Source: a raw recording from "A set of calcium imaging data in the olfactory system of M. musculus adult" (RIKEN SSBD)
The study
Two-photon GCaMP imaging in living adult mice, from sensory neurons to olfactory bulb mitral/tufted cells, comparing activity during nasal airflow and during odors at several dilutions.

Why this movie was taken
It is one of a series with benzaldehyde/ethyl hexanoate mixtures under periodic or continuous airflow. This one is labelled 'EHXbz' 1:10000 (proportions unknown), periodic airflow, one artificial sniff per 0.6 s (inferred). The signal is inferred to come from mitral/tufted cell dendrites in glomeruli; GCaMP variant not recorded. Both panels show the same 509 x 24 µm strip, about 0.66 µm per displayed pixel. Top: fluorescence in gray (brighter when calcium rises), fixed contrast. Bottom: dF/F against the mean of 41-46 s, blurred: black no change, red +30%, yellow +80%, white +150% or more, blue -25%, cyan -50%. 188 frames, 0.106 s apart, each the mean of 3 scans, cover 41.0-60.8 s of a 315 s recording. Stimulus times are not recorded; the first of six odor presentations is inferred from other sampled trials to start near 48 s (about frame 66). No motion or bleaching correction, so movement or focus drift can also change brightness. It was not chosen for its content and may be uneventful.

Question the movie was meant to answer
Does fluorescence along the strip change during periodic airflow and around the inferred odor time, and if so where, when and in which direction?

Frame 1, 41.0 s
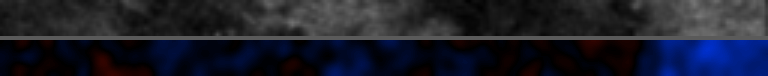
The strip crosses the input layer of a living mouse's olfactory bulb, where sensory axons carrying the same odorant receptor converge on glomeruli and release glutamate onto mitral and tufted cell dendrites. Depolarisation lets calcium into these dendrites and GCaMP brightens, so the signal, inferred to come from their tufts, reports bulb output neurons after periglomerular and short-axon cell inhibition has shaped their input. Airflow alone can drive the system: in other work, many sensory neurons respond to pressure as well as odorants, giving some glomeruli a sniff-locked rhythm. Here artificial sniffs, about one per 0.6 s, should set that background before a dilute benzaldehyde/ethyl hexanoate mixture arrives, probably near 48 s. The test is whether odor adds to, suppresses or retimes this activity.

For now the bulb is in its pre-odor state. Brighter patches separated by dimmer neuropil probably mark dendritic tufts of different glomeruli. Most sit near their 41–46 s mean, but one patch at the end of the strip, at least 80 µm wide and so glomerulus-sized, averages about 13% below its own. Its sharp border suggests one glomerulus caught in a low-calcium phase, perhaps between sniff-driven rises; a single frame cannot establish rhythm or exclude local movement.

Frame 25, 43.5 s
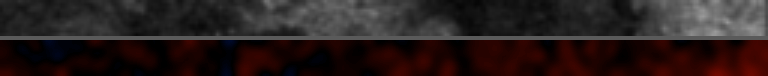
The glomerulus at the end of the strip is cycling, which supports the earlier idea that it had been caught in a trough. Its mitral/tufted tufts gain and lose calcium four times in these 2.5 s: they sit about 13–16% below their mean at 41.0, 41.5, 42.2, 42.7 and 43.3 s and rise to 11% above at 41.2 s, 15% at 41.8 s, only 7% at 42.4 s and 18% at 43.0–43.1 s. The spacing is one rise per 0.6 s, as expected if each airflow pulse excites sensory axons and the tufts recover between pulses.

Most of the strip joins in at about a third of that size, swinging roughly 5% either way in the middle glomerulus and the dim regions, while the opposite end barely moves. Airflow drive therefore reaches many glomeruli but differs between them. The tissue shows no measurable sideways movement in step with the sniff, so displacement along the strip cannot make the rhythm; focus shifts remain possible. In a continuous-airflow recording of the same strip this regular rhythm is absent, which points to the pulses as its source. This is probably airflow-driven background before odor.

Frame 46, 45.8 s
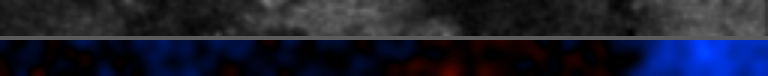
The airflow-driven rhythm continues in the glomerulus at the end of the strip, and its timing fits the inferred sniff period well. Its mitral/tufted tufts sit low at 44.0, 44.5, 45.1 and 45.8 s, about 13–19% below their mean, and rise 13–18% above it at 43.7, 44.2, 44.8 and 45.5 s. Each pulse probably drives a brief volley of sensory input, then calcium clearance and GCaMP decay empty the signal. The trough at 45.8 s, nearly a fifth below, is the deepest so far. Because the reference averages peaks and troughs, it need not mean inhibition.

The rest of the strip follows weakly but runs slightly ahead. At 45.0 s the dim region beside the end glomerulus has already dipped about 7%, while that glomerulus is still on its way down, and at 45.8 s it is back near its mean when the end glomerulus is lowest. Scattered light from that glomerulus cannot produce such a lead; earlier sensory drive or a faster decay might. No odor response is evident yet.

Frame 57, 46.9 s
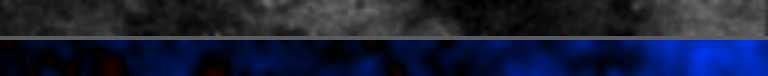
The end glomerulus goes through two more rises and falls, keeping the roughly 0.6 s rhythm expected from artificial sniffs. Its mitral/tufted tufts go from nearly a fifth below their mean to about an eighth above within 0.2 s, reach a trough again by 46.3 s, rise just as high by 46.6 s and are low again now. Each airflow pulse probably drives a brief volley of sensory input.

The rest of the strip follows each pulse. It brightens broadly at 46.0 s, and at 46.5 s the middle glomerulus is already about 7% up while the end glomerulus is only just above its mean. That argues against scattered light from the end glomerulus and hints that glomeruli peak at different sniff phases, as in other bulb recordings. The last fall, about a quarter of the signal in 0.2 s, is fast for many GCaMP variants, so airflow-linked focus shifts may contribute, although a shared shift would not by itself make one region lead another. No sustained odor response is visible yet.

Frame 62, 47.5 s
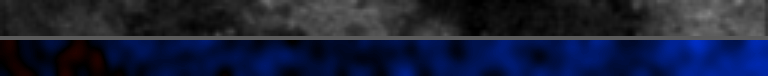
The end glomerulus completes one more airflow-driven cycle: its mitral/tufted tufts climb from a trough nearly a fifth below their mean at 46.9 s to about an eighth above at 47.2 s, then sink to about an eighth below by 47.5 s, still falling. The peak is no larger than earlier ones, so the drive is probably still airflow alone.

The order across the strip adds to the evidence for different sniff phases. The dim neuropil beside this glomerulus is back near its mean at 47.0 s while the tufts are still low, and dips below it at 47.4 s while they remain slightly raised. Averaged over the sniffs so far, it leads by a little under 0.1 s. Shorter input latency or stronger local inhibition that ends the rise sooner could produce such an offset, and a focus shift shared by the whole strip could not. The opposite end stays at its mean. No odor response is evident.

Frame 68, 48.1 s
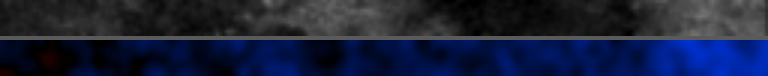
A small patch of dendrites just beyond the middle glomerulus gives another sign that different inputs peak at different sniff phases. It is about 35–40 µm across, perhaps the edge of a glomerulus crossing the strip, and it is already edging up at 47.6 s while the end glomerulus sits in its trough. By 47.7 s its brightest part is a little over a tenth above its mean, roughly 0.2 s before the end glomerulus peaks, and it fades sooner. Over the sniffs so far its lead averages close to 0.1 s, so this sniff is at the long end, partly because peaks fall between samples. Scattered light from the end glomerulus cannot explain that lead. Faster sensory drive or earlier local inhibition might.

The end glomerulus repeats its airflow cycle, peaking about a tenth above its mean at 47.9 s and falling about a sixth below by 48.1 s, while the rest of the strip rises and falls weakly with it. The peak is no larger than before, so no odor effect is evident near the inferred onset. The current trough is a poor test; the next sniff should be more informative.

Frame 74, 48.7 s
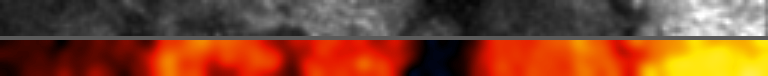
The bulb now breaks out of its airflow rhythm, probably because odor has arrived. After a weak airflow rise at 48.4 s, no more than about a tenth above the mean, the end glomerulus relaxes to near its mean by 48.6 s. Its mitral/tufted tufts then jump to at least 80% above it within about 0.1 s, just when the sniff cycle predicts a trough. Ligand binding probably recruits many more sensory neurons in a synchronous volley, earlier in the cycle than airflow does.

Three other glomerulus-sized regions rise together by roughly 35–50%. One is the dim area beside the end glomerulus, so it probably contains low-baseline tufts rather than mere background neuropil, though scattered light may add something. The far opposite end rises only weakly.

The small early-peaking patch beyond the middle glomerulus leads again at 48.3 s, yet stays at or just below its mean now. Its tufts may receive airflow-sensitive input not tuned to this mixture, or be inhibited by neighbours. This sharply bounded pattern argues against a focus shift.

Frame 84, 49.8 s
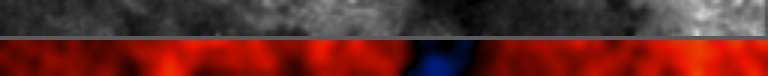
The odor drive comes as two separate volleys about 0.6 s apart, one sniff period. The end glomerulus peaks at about +125% at 48.9 s, falls to about +25% by 49.3 s, rebounds to about +125% at 49.5 s and is near +30% now. Both peaks come about 0.15 s earlier in the cycle than its airflow peaks did. The pacing need not come from the sniff itself, because a continuous-airflow recording of the same strip also shows two volleys 0.6 s apart; pulsed odor delivery would explain both. Calcium clears only partly between volleys. The region beside it and one toward the opposite end repeat their roughly +50–60% peaks.

The middle glomerulus behaves differently. Its tufts reach about +80% at 48.9–49.1 s, slightly later than their neighbours, but stay near +30% through the second volley. Presynaptic inhibition, local interneurons or receptor adaptation could explain this. The opposite end, called weak earlier, was really late: it reaches about +30% at 49.1 s, then barely repeats.

Part of the small airflow-sensitive patch drifts below its mean, by about an eighth now, and misses the airflow rises expected near 48.9 and 49.5 s. Reduced sensory drive or local inhibition could do this; in other work suppressed mitral/tufted calcium nearly always went with suppressed glutamate input (PMC8059884).

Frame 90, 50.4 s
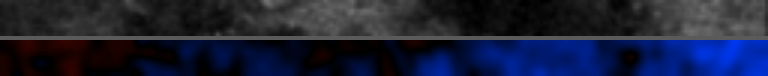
The strong odor drive stops: no third volley comes when it would be due, at about 50.1 s. The end glomerulus falls from its second odor peak to just below its mean by 50.0 s, holds about 5% below through 50.3 s, where airflow alone used to lift it by about an eighth, then drops to about a sixth below now. The odor pulse has probably ended. A continuous-airflow recording of the same strip also shows just two volleys and then a dip below the mean, so the end of odor and the low signal after it do not depend on airflow pulses. Local inhibition, receptor adaptation or an afterhyperpolarisation could hold the tufts down.

The small airflow-sensitive patch does the opposite. Its tufts climb from about an eighth below their mean to about a tenth above by 50.1 s, the phase of its earlier sniff peaks, then dip again. Airflow therefore probably continues, and this recovery favours a transient odor-linked dip over steady focus drift.

The middle glomerulus and opposite end decay more slowly, while the region beside the end glomerulus sinks below its mean, so calcium clearance or residual input differs between glomeruli.

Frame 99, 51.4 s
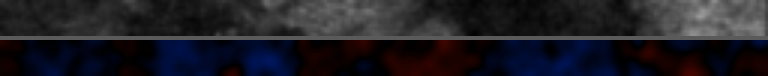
The bulb is returning to its airflow rhythm, on a lowered calcium level and with no odor-sized volley. The end glomerulus reaches about a fifth below its mean at 50.5 s, slightly deeper than any trough before odor, recovers only to about 6% below by 50.9–51.0 s, sinks again by 51.1–51.2 s and is just above its mean now. The rise at 50.9 s falls where an airflow peak was due, so the tufts do respond to that pulse but start from a lower level. Inhibition, an afterhyperpolarisation or reduced tonic input could hold them down; a similar dip follows odor under continuous airflow, so weaker sniff pulses are not needed to explain it.

The small airflow-sensitive patch again leads. Its tufts and those of the middle glomerulus rise by 5–9% at 50.7–50.8 s, while the end glomerulus is still low, and the patch rises again at 51.3 s. That spacing fits the sniff period, strengthening the case for continued airflow and relief from its odor-linked dip.

The opposite end loses its slow odor tail, while the dim regions, one beside the end glomerulus and one toward the opposite end, stay about 4–12% below their mean. The aftereffect therefore differs between glomeruli.

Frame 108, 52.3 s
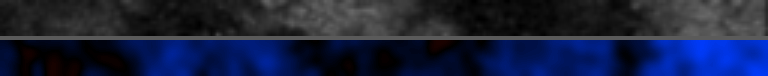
The airflow rhythm is back in the end glomerulus, but around a lower level. Its mitral/tufted tufts are near their mean at 51.5 and 52.0 s and about a fifth below it at 51.7–51.8 and again at 52.3 s, which fits one cycle per 0.6 s sniff. The troughs are slightly deeper than most before odor, and the peaks fall well short of the earlier 11–18%, so the whole cycle has shifted down and its swing is also somewhat smaller. Reduced tonic input, lingering inhibition or an afterhyperpolarisation could lower the level; receptor adaptation, presynaptic inhibition or depressed transmitter release could trim each volley.

The small airflow-sensitive patch keeps its lead, edging up at 51.8 s while the end glomerulus is still in its trough, and its swing is about as large as before odor.

Two dim regions, one beside the end glomerulus and one toward the opposite end, stay about 3–12% below their mean through the cycle, whereas the opposite end hovers near its own. The regions left low are among those the odor drove, but the strongly driven middle glomerulus is close to its mean again. This uneven deficit suggests an odor aftereffect rather than general bleaching, though local focus drift could contribute.

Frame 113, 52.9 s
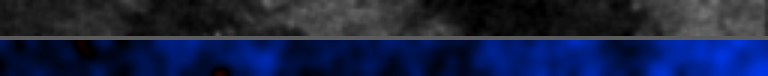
The end glomerulus completes a full airflow cycle, sampled closely enough to show that its peak is still low after odor. Its mitral/tufted tufts climb from nearly a fifth below their mean at 52.3 s to about 4% above at 52.7 s, then fall to about a sixth below by 52.9 s. The 0.6 s period is unchanged, but the peak falls short of the earlier 11–18%. A missed peak is therefore a less likely explanation; a lowered tonic level together with residual receptor adaptation, presynaptic inhibition or depressed release fits better.

The small airflow-sensitive patch again starts first, back at its mean by 52.4 s while the end glomerulus is still low. This time it stays raised until 52.7 s, so its lead here is in onset rather than peak.

The region beside the end glomerulus comes closest to its mean at 52.5 s but sinks again as that glomerulus peaks, which scattered light cannot explain and which repeats its usual early phase. The weak strip-wide dip by 52.9 s is probably the shared sniff trough.

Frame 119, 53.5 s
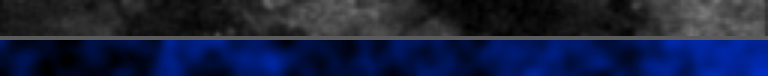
The bulb completes another airflow cycle, and the end glomerulus reaches a little higher than on the previous sniff. Its mitral/tufted tufts climb from about a sixth below their mean at 53.0 s to just under a tenth above at 53.3 s, then fall to about a seventh below by 53.5 s. The peak is still short of most before odor, and the trough is shallower this time, so the level as well as the drive may be recovering; one cycle cannot establish a trend.

The small airflow-sensitive patch rises at 53.0–53.1 s, while the end glomerulus is still low, and its brightest part peaks near +9% at 53.1 s, two samples ahead. Its place in the sniff is thus the same as before odor, as if its input had come through unchanged.

The region beside the end glomerulus reaches its mean at 53.2 s, then sinks as that glomerulus peaks. The dim region toward the opposite end barely joins the cycle, staying 6–10% low, perhaps from lingering inhibition or less tonic input; focus drift could contribute.

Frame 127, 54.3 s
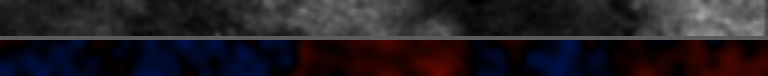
The bulb runs through one more full airflow cycle and starts another, and the end glomerulus repeats a peak of the same reduced size. Its mitral/tufted tufts rise from about a seventh below their mean at 53.6 s to 8% above at 53.8 s, fall again to a fifth below by 54.1 s, and are slightly raised and climbing steeply now. The last trough is deeper than those at 53.5–53.6 s, so the level from which each volley starts still varies. Receptor adaptation or presynaptic inhibition may limit each volley, although a brief peak could fall between samples.

The small airflow-sensitive patch starts each rise while the end glomerulus is low, at 53.7 and 54.2 s. The middle glomerulus rises weakly in both, to about 4% now; the difference between the two sniffs is within noise. The end glomerulus is still far below its mean when the patch begins its second rise, which argues against a strip-wide focus shift.

The region beside the end glomerulus stays below its mean, by as much as a tenth at 54.0 s, and nears it now.

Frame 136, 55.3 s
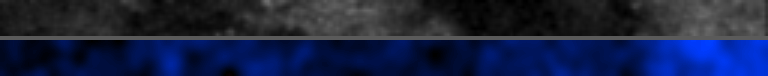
The airflow rhythm continues for nearly two more sniffs, and in the first the end glomerulus reaches its pre-odor peak again. Its mitral/tufted tufts climb to about 14% above their mean at 54.5 s, a rise from trough of about a third of the mean, then fall to nearly a fifth below at 54.8 s. The next sniff lifts them only to about 3% above at 55.0 s, and they are a fifth below again now. The glomerulus can therefore still give a full-sized airflow response six seconds after odor onset, so any lingering adaptation or presynaptic inhibition is partial and varies from sniff to sniff. Uneven sampling of brief peaks adds to that variation.

The small airflow-sensitive patch leads again, back near its mean in the 54.8 s trough and about a tenth above it at 54.9 s. By 55.0 s the middle glomerulus has joined it at about +4%.

Most of the strip dips at 54.7 s and now, just ahead of or with the end glomerulus, as a shared sniff trough would. No odor-sized volley appears.

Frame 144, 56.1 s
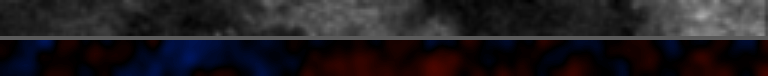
The bulb keeps following airflow, and the end glomerulus peaks low on this sniff. Its mitral/tufted tufts climb from a fifth below their mean at 55.3 s to about 5% above at 55.6 s, fall to about a sixth below by 55.9 s and are just above the mean now. Close sampling around this peak makes a missed large rise unlikely, so residual adaptation, presynaptic inhibition or a lowered tonic level remains plausible. The trough is as deep as before odor, so calcium still clears between pulses.

The small airflow-sensitive patch leads again, rising by 5–8% at 55.4–55.5 s and starting up at 56.1 s while the end glomerulus is low. The middle glomerulus follows weakly, staying near its mean in the first rise and about 3% up in the second. The opposite end rises by about 2% with the end glomerulus at 55.6 s.

The dim region toward the opposite end stays about 5% low. The region beside the end glomerulus tops out near its mean at 55.5–55.6 s, then sinks while that glomerulus is still raised, keeping its earlier phase.

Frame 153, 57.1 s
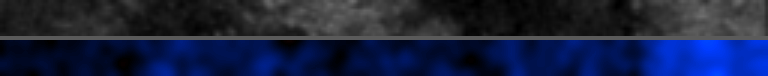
The bulb runs through almost two more airflow cycles, and its glomeruli have recovered unequally since the odor. The end glomerulus peaks only about 4–5% above its mean at 56.3 s and again at 56.8–56.9 s, with troughs about a fifth below at 56.6 and 57.1 s. Peaks are lower than before odor and troughs slightly deeper, so its calcium level has shifted down as well as its swing shrinking a little. Bleaching or drift could lower both in this way, but the small patch and the middle glomerulus have returned close to their own means, so a uniform loss across the strip does not explain it. Residual inhibition or less tonic input fits better.

The small airflow-sensitive patch rises almost to its pre-odor peak at 56.7 s, while the end glomerulus is still low. That argues against a generally weaker airflow pulse. The middle glomerulus swings weakly in both cycles.

The region beside the end glomerulus reaches its mean during both rises, while the dim region toward the opposite end stays slightly low. The strip-wide dips at both troughs recur with each sniff and are probably mostly its low phase.

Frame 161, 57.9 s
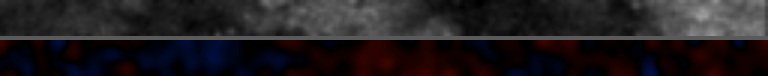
The bulb goes through one more complete airflow cycle and starts the next, with no new odor-sized volley. The end glomerulus's mitral/tufted tufts climb from a fifth below their mean at 57.1 s to 8% above at 57.4 s, then fall to a fifth below by 57.7 s and are just above the mean now. This peak is higher than the last two but below the full-sized one at 54.5 s, so the response still varies from sniff to sniff rather than steadily recovering.

The small airflow-sensitive patch leads both rises, at 57.2 and 57.9 s, while the end glomerulus is low; faster sensory drive would fit. The middle glomerulus follows both weakly, at about +3%.

The region beside the end glomerulus reaches its mean at 57.3–57.4 s and again now, but dips by about 5% at 57.5 s, when the end glomerulus is only back at its mean, and a tenth at 57.6 s. The dim region toward the opposite end remains slightly low, from lingering inhibition or focus drift.

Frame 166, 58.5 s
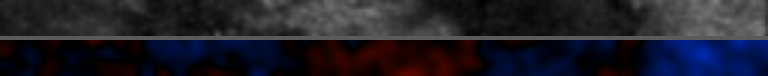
The bulb completes another airflow cycle, with no sign of a new odor volley. The end glomerulus's mitral/tufted tufts peak at about 5% above their mean at 58.1 s, fall to nearly a fifth below by 58.3–58.4 s as calcium clears, and start to recover by 58.5 s. The peak is lower than the one at 57.4 s and well short of most before odor, so the aftereffect persists about eight seconds after the last odor volley. Lingering presynaptic inhibition, receptor adaptation or reduced tonic input remains possible.

The small airflow-sensitive patch switches on at 58.4 s, reaching about +5% while the end glomerulus is at its lowest, and the middle glomerulus joins within about 0.1 s, at +4%.

The rest of the strip dips by 6–9% at 58.3 s. A slight focus change could add to that shared sniff trough, but not explain the opposite changes that follow.

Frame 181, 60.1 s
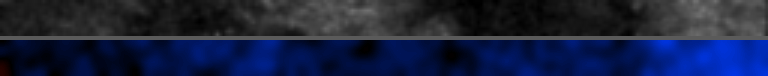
The bulb goes through nearly three more airflow cycles without a new odor-sized volley. The end glomerulus's mitral/tufted tufts are low at 58.9–59.0, 59.5 and 60.1 s, about one sniff apart and 17–20% below their mean. They reach about a tenth above it at 58.7 s but only 3–4% at 59.2 and 59.8 s. The troughs are as deep as or slightly deeper than those before odor, so calcium still clears between pulses. The uneven peaks fit partial adaptation or presynaptic inhibition that varies from sniff to sniff, on a lowered tonic level; brief peaks falling between samples add some of the variation.

The small airflow-sensitive patch is already slightly raised in the 59.0 s trough and reaches about +8% a tenth of a second later, keeping its lead. The middle glomerulus rises to about +5% on both of the last two sniffs, so its weak coupling holds.

Most of the strip dips weakly at 58.8–58.9, 59.4–59.5 and 60.1 s, as each sniff ends, with at most a small contribution from focus.

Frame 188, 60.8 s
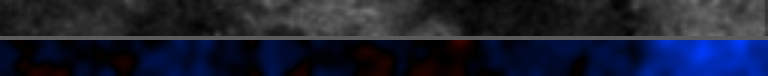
The bulb completes one more airflow cycle, and the end glomerulus gives one of its weakest well-sampled rises. Its mitral/tufted tufts climb from a fifth below their mean at 60.2 s only to just under the mean at 60.4–60.5 s, then fall to nearly a quarter below by 60.7 s, the deepest trough of the movie, and begin to recover now. The rise is somewhat smaller than before odor and starts from a lower level. Lingering presynaptic inhibition, receptor adaptation or less tonic input fits, though a slight bleaching or focus loss could also lower this cycle.

The small airflow-sensitive patch still leads, edging up by about 3% at 60.3 s and rising again now while the end glomerulus is low. The middle glomerulus barely rises above its low in the first cycle and returns to its mean in the second.

Across the movie, odor probably drove two large volleys and may briefly have suppressed part of this patch. Airflow rhythm then returned, with a lowered calcium level and a slightly smaller swing in the end glomerulus about eleven seconds later.

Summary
Sensory axons sharing one odorant receptor converge on each glomerulus and excite mitral/tufted dendrites, while local interneurons shape that drive. Here the end glomerulus followed artificial sniffs from 41.0 to 48.1 s: its tufts swung from about 16% below their mean to about 13% above every 0.60 s, probably as airflow excited sensory neurons and calcium then cleared. Most other regions followed at about a third of that size, some of them up to 0.1 s earlier. From 48.7 s, probably on odor arrival, the bulb produced two large volleys. The end glomerulus reached about +125% at 48.9 s and again at 49.5 s. The middle glomerulus and opposite end responded strongly only to the first, while part of a small airflow-sensitive patch fell about a tenth below its mean. No third volley came, most likely because the odor ended. The airflow rhythm returned from about 51 s on a calcium level about 6% lower in the end glomerulus, with a swing about a fifth smaller. One peak, at 54.5 s, still reached its pre-odor size.

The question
Partly answered. Fluorescence clearly changes during periodic airflow, rising and falling once per sniff, most strongly in the end glomerulus; 46.9–47.5 s shows one full cycle. A continuous-airflow recording of the same strip lacks this regular rhythm, so the pulses probably drive it. Around the inferred odor time, several glomerulus-sized regions brighten sharply from 48.7 s, with volleys near 48.9 and 49.5 s, while part of the small patch dims until about 49.9 s. Sharp borders, differing phases and no measurable sideways movement argue against motion for these main changes; focus shifts cannot be fully excluded. The continuous-airflow recording also shows two volleys 0.6 s apart, so their pacing may come from pulsed odor delivery rather than the sniff. The movie cannot prove that odor caused the volleys, because stimulus times are unrecorded. Nor can it show whether the mixture, rather than either component, matters.

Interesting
1. The end glomerulus and the dim regions stay several percent low after odor, while the patch and the middle glomerulus return close to their means. The end glomerulus shows this also in the other two recordings of the strip, including under continuous airflow, so weaker sniff drive alone is not the cause. Reduced tonic release, presynaptic inhibition or receptor adaptation could be. Fairly sure of the drop, unsure of the cause. Compare odor with blank trials, imaging axon terminals and tufts together, with GABA-B receptors blocked.

2. The small patch and the region beside the end glomerulus lead that glomerulus by just under 0.1 s on average. Part of the patch dips during odor here, but it rises by about a tenth in the other two recordings, perhaps partly from scattered light. Sure of the lead, unsure of suppression. In other work suppressed mitral/tufted calcium nearly always went with suppressed glutamate input, giving little support to lateral inhibition (PMC8059884). Record faster with an airflow trigger and image glutamate and calcium together.

3. The middle glomerulus reaches about +80% on the first volley but stays near +30% through the second, while the end glomerulus repeats. Both other recordings show the same weaker second response, so it probably belongs to this glomerulus. Adaptation or feedback inhibition may differ between glomeruli. Fairly sure of the pattern. Test the remaining five presentations, each component alone, and different sniff intervals.

